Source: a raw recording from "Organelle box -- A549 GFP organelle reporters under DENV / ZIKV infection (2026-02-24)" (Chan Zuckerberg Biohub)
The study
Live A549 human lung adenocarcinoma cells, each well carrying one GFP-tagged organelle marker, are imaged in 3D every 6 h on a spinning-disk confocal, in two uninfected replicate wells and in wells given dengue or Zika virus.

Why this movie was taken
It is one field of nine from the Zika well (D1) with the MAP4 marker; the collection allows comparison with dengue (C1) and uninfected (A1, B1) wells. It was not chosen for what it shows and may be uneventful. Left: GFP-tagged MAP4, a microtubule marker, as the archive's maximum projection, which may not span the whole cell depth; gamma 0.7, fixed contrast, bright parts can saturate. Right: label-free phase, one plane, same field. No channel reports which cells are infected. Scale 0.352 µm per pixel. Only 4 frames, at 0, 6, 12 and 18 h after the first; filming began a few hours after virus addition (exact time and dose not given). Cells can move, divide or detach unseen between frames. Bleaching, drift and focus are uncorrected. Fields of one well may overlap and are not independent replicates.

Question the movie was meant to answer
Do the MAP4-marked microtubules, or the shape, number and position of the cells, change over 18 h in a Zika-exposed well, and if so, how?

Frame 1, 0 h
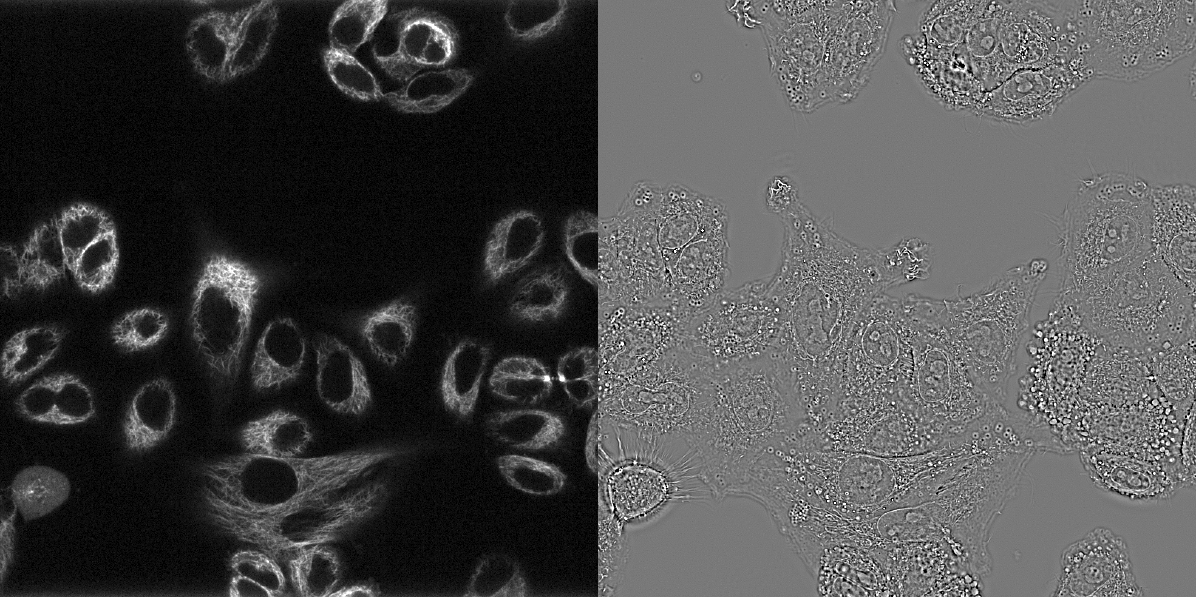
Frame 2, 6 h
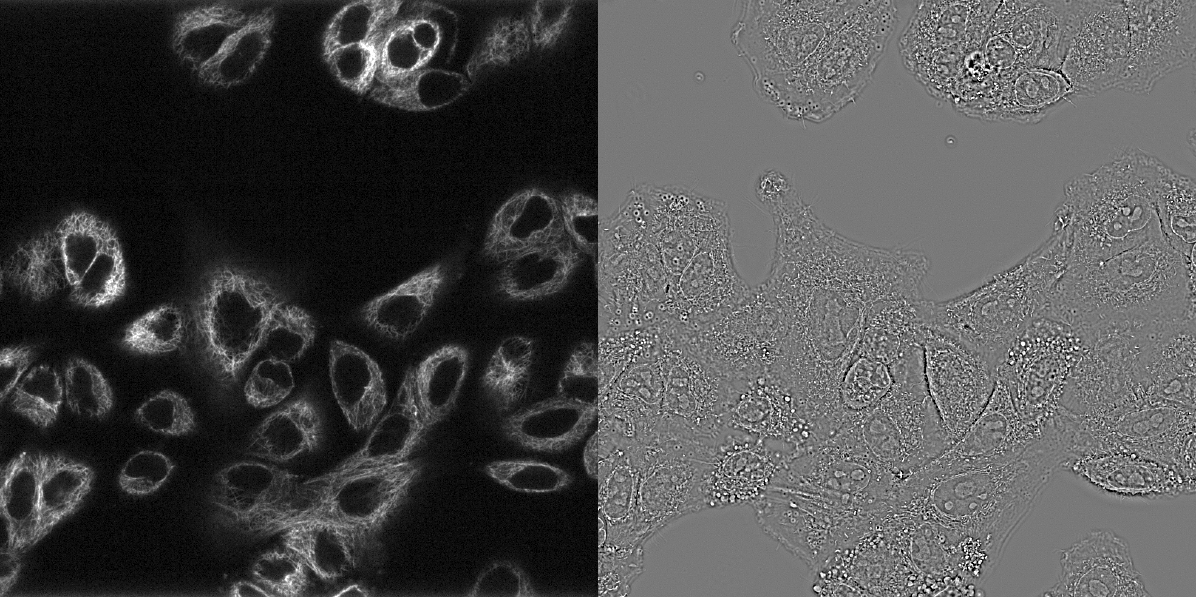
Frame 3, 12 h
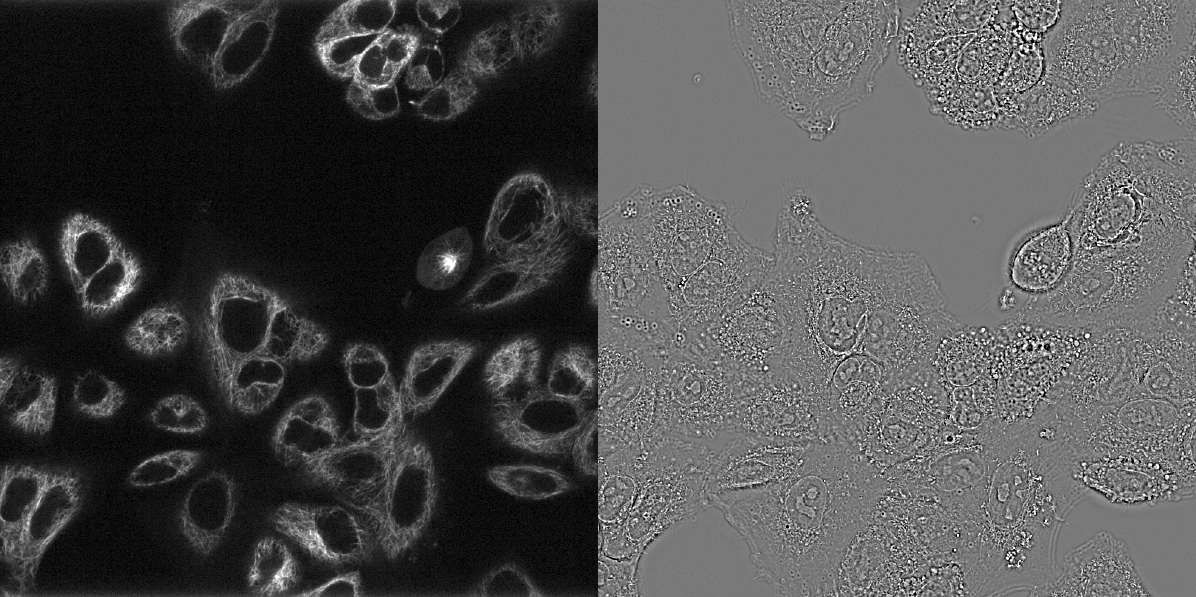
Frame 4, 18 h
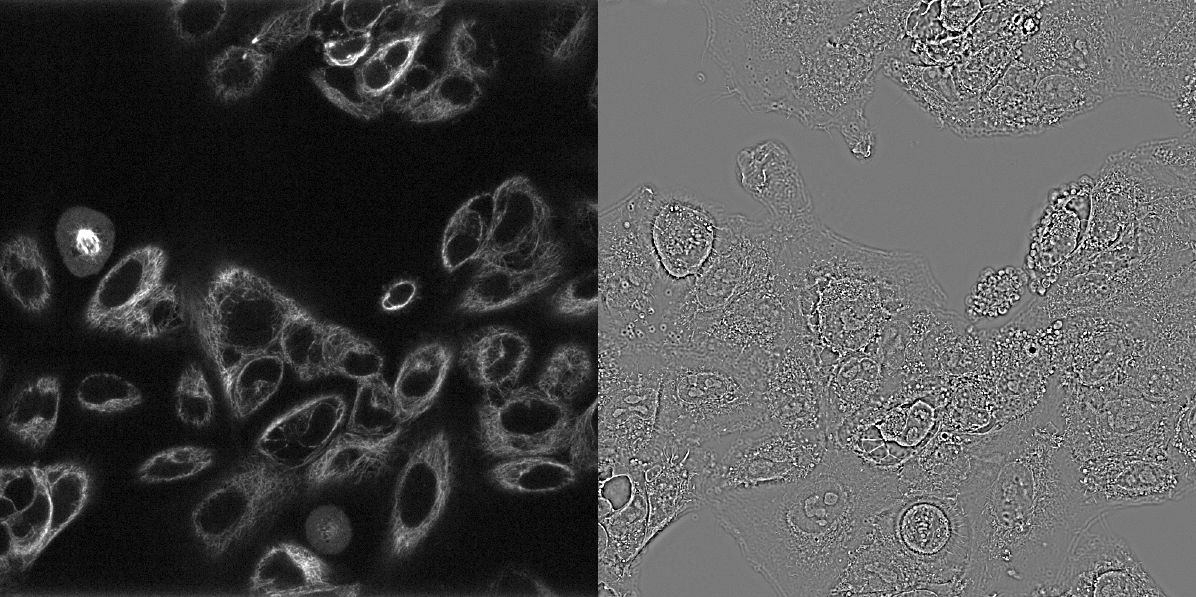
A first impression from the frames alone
An ordinary-looking cell becomes lobed, then strongly compartmented, within about 12 h while its microtubules persist. Seen: a cell at nearly the same place has a plain filament basket at 6 h and a lobed or bilobed MAP4-free space at 12 h. At 18 h it has a continuous MAP4 rim with thin curved strands crossing dark spaces, and phase shows a refractile mass beside smooth compartments. Inference: the 12 h lobing may be an early stage, with growing compartments indenting the nucleus and sweeping filaments into strands. ER vacuolation is known for Zika in other cell types, but endocytic swelling, stress, engulfment of a neighbour or trapped fluid would also fit. Identity across the 6 h gaps is probable, not proven.

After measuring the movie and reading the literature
One cell becomes chambered by 18 hours
In a Zika-exposed well, one lung-cancer cell that looked ordinary at 6 and 12 h had, by 18 h, several compartments divided by thin walls beside its nucleus; it is 1 cell in 6 movies, and neither its cause nor whether the compartments lie inside the cell can be told.

Two tests the viral reading needs cannot be run: no z planes show whether the compartments are enclosed, and no stain shows infection. A third came out weak: across five traced walls, MAP4 signal did not exceed shifted placements at the usual level (0.058; one wall 0.004, the rest 0.09 to 0.56), and a ridge correlation was not significant. The claim kept is therefore narrow: 1 cell, in 1 of 6 movies, became compartmented in phase between 12 and 18 h.

The cell can be followed by its MAP4-free space, which moves 8.1 µm from 6 to 12 h and 1.9 µm from 12 to 18 h, with the next candidates 23.6 and 15.7 µm away. Identity is likely, not proven.

The 12 h lobing is visible but the space hardly changes from 6 h: about 101 to 114 µm2, solidity 0.906 both times. Phase shows a nucleus and no added chamber. About a quarter to a third of spaces in uninfected fields are as non-convex. Nothing supports lobing as an early stage.

At 18 h, phase shows a nucleus with two nucleolus-like bodies and a granular patch in a refractile border, beside at least four polygonal chambers with thin walls. A MAP4 rim surrounds the whole. Chambers look smooth by eye, but phase variation in windows that may include walls was not low. Saturation, drift and bleaching do not explain it. Projection could place strands from other heights over the spaces, but cannot create the single-plane phase walls; phase reconstruction can ring near strong edges.

A single vacuolated cell is favoured (about 0.5, inference) over trapped fluid between cells (0.25; such gaps occur uninfected), cell-in-cell (0.15; no crescent host nucleus) and dying, overlapping or defocused cells (0.1).

A thin-wall detector recovered this cell at rank 11 of 137 windows and the 16 top windows contained no second septated cell; most were mitoses and borders, in all conditions. High-contrast dark spaces at 18 h were 11/74 in two Zika fields, 3/54 in dengue and 2/133 in uninfected, but this is one Zika well, a late-chosen threshold, clustered spaces, and partly cells after mitosis. It is not evidence of a viral effect.

The record has no paper. The nearest opened report is vacuolization in Zika-infected myoblasts; A549 cells also vacuolate with a drug and no virus. What is new is at most one live MAP4 view of such a cell. z planes, antigen staining and blinded counts would decide.

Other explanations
1. Trapped extracellular fluid, or a retracting cell tied to neighbours by folds or fibres, about 0.25. For: a smooth MAP4-free gap between cells in an uninfected field (UN1_7, 12 h), a smooth chamber beside a cell near (490,205) in this movie at 18 h, and weak MAP4 in four of five walls. Against: a MAP4 rim runs outside the chambers.
2. Cell-in-cell (entosis), about 0.15. For: dense refractile body inside a rim. Against: one nucleus identified and no crescent outer nucleus as in published entosis; the dense body lacks a bright MAP4 basket.
3. Dying or rounding cell, overlapping cells, or focus, about 0.1. For: raised refractile cells occur in all conditions, and a neighbour was refractile at 6 h yet flat at 12 h. Against: distinct walls and retained nucleolus-like bodies.
Within the vacuole reading, ER, endocytic and general stress swelling cannot be separated.
PROJECTION: the GFP maximum projection can stack strands from other heights over the dark spaces, and could make a rim or a MAP4 'wall' that is not in the same plane as the phase wall. It cannot make the phase septa, which come from one plane, although phase is a computed reconstruction and ringing near strong edges is possible. No averaging over time or splicing was found; 6 h sampling hides the transition.

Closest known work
Nearest opened: PMC7508361, vacuolization with paraptosis-like features in ZIKV-infected human myoblasts at 48 h by electron microscopy. Same: vacuoles in a ZIKV culture. Differs: cell type, time, infection shown there. Left as new: only a live MAP4 view of one chambered A549 cell, infection unknown.
PMC9555206 (opened): vacuoles in ZIKV-infected neural progenitors; cites Monel 2017 for massive vacuolization in HeLa, fibroblasts and astrocytes.
Monel 2017 (PMC5470047): tried, not in the open collection.
PMC13288479 (opened): ZIKV and WNV in A549, microtubule cage round nucleus and replication sites at 24 h; passages read describe no septated vacuoles.
PMC8699624 (opened): ZIKV viroplasm and microtubule cage in SNB19; fixed cells.
PMC9431523 (opened): ZIKV cytopathic effect in A549 by impedance; no vacuole passage returned.
PMC7290589 (opened): ZIKV and interferon in A549; vacuolization only in a citation.
PMC9267113 (opened): drug-induced macropinocytic vacuoles in A549 without virus; round.
PMC5624876 (opened): entosis in A431/MCF7; crescent outer nucleus.

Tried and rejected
MAP4 in the walls as a general property: not supported (p about 0.06 as a set, one of five individually; ridge correlation r = 0.07). Solidity as an infection readout: uninfected fields contain equally non-convex large spaces, with lower phase contrast. Thin-wall detector as a count: not specific, 10 of the 16 top windows were in other conditions or showed mitosis or borders were common; used only to search for further cases. Fisher test on phase-contrast counts (odds ratio 11, p = 0.0003): not used, because of post-hoc threshold and pseudoreplication. Drift, saturation and bleaching as causes: rejected.

